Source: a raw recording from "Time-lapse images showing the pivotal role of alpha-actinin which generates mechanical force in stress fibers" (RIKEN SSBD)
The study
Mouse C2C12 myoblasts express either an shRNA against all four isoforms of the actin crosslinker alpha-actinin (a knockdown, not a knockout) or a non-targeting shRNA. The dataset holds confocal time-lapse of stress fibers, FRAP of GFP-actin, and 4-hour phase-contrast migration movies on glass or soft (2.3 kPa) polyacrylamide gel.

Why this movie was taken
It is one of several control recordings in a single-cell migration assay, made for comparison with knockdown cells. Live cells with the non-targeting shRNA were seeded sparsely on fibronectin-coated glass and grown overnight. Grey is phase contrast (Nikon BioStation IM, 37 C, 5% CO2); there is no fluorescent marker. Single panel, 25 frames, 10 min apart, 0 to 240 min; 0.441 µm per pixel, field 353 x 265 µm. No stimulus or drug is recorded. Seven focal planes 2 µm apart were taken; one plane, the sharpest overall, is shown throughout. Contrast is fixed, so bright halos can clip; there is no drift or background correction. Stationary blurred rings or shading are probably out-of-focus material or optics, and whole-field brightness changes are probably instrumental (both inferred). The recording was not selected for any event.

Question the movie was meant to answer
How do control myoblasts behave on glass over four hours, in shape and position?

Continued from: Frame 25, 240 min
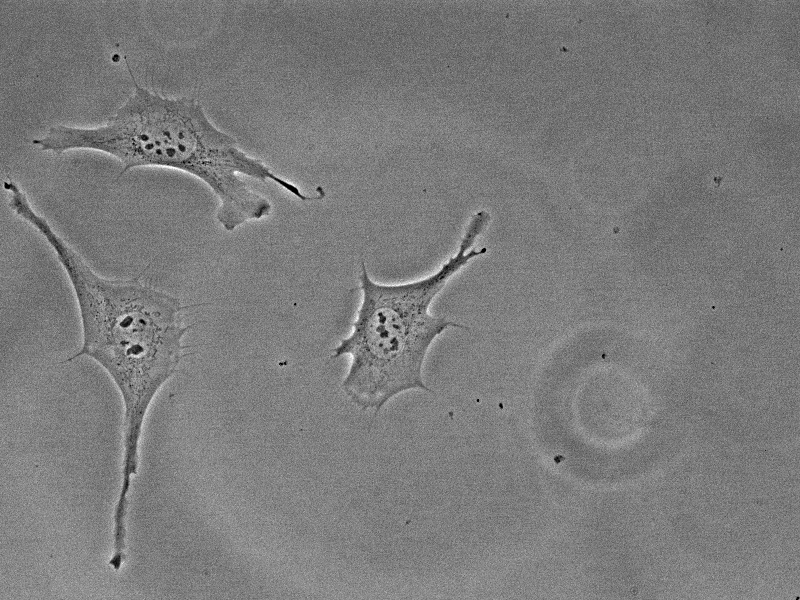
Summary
Myoblasts crawl by extending actin-rich protrusions, gripping fibronectin and pulling with myosin until the rear releases; mitosis temporarily dismantles this system. Here a spread myoblast partly rounded and formed a metaphase-like plate by 20 min, entered anaphase by 30 and had cleaved by 40, keeping a shortened, beaded tail attached. The tail-side daughter respread along that anchor at once, while her sister was still a tall ball at 40 min and flattened over the next half hour. Nuclei with nucleoli had reformed by about 60 min.

The daughters pulled apart on a thread that was barely detectable at 100 min and had parted from the tail-side daughter by 110, so abscission is probable. From 120 min both crawled on diverging paths, their nuclei parting from about 34 µm at 60 min to 111 µm at 240. The tail-side daughter stretched between two opposed arms and slowed to about 2 µm per 20 min; her sister advanced behind one main arm whose tip forked. A neighbour that did not divide moved furthest, while repeatedly replacing her fronts. Actin, adhesions and myosin were never visible, so the molecular steps are inferred.

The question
Partly answered. Control myoblasts on glass spread into multipolar cells with concave edges and move their bodies more slowly than their arms. Arm lifetimes vary: the neighbour gained and lost fans and spikes within 10–20 min, whereas the tail-side daughter's two main arms grew from about 140 min to the end. Between 120 and 240 min the neighbour's nucleus moved roughly 54 µm net, against about 20 µm for each daughter. In two other control recordings, three cells that did not divide moved only about 10–13 µm in that period, so the neighbour was unusually fast rather than the daughters slow. The frames from 120 to 240 min show this best.

The 0–100 min frames show division and respreading, so the original cell's displacement is not a migration measurement. Three cells, two of them sisters, cannot define a control average, and nothing in this recording alone shows what alpha-actinin contributes.

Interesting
1. The daughter that inherited the attached tail respread first (40–60 min). In other cells, retraction fibers carry a memory of the mother's shape (PMC7614879), and elongated cells that round incompletely can divide into unlike daughters (PMC7619237). Residual adhesions may likewise pass a head start, and perhaps polarity, to one daughter here. The asymmetry is clear, its cause uncertain. Cutting the tail by laser during metaphase, with labelled paxillin, would test it.

2. A dark dot jumped about 15 µm along the bridge line by 110 min, came to rest by 130 and then stayed almost fixed on the glass to 240 min. It could be a midbody remnant released outside both cells, with the cut on the tail-side daughter's flank coming first. I am moderately unsure, because debris looks similar. Fluorescent MKLP1 and tubulin would settle it.

3. The tail-side daughter slowed as her arms grew to span about 170 µm. The neighbour slowed too, from about 12 to 5 µm per 20 min between 160 and 240 min, as her own opposed arms spread from about 95 µm at 180 min to 130 µm. Balanced traction may hold a cell back, and losing a front may free it. The slowing is clear, but the explanation is a guess. Severing one arm by laser during traction force microscopy should make the nucleus move toward the other.

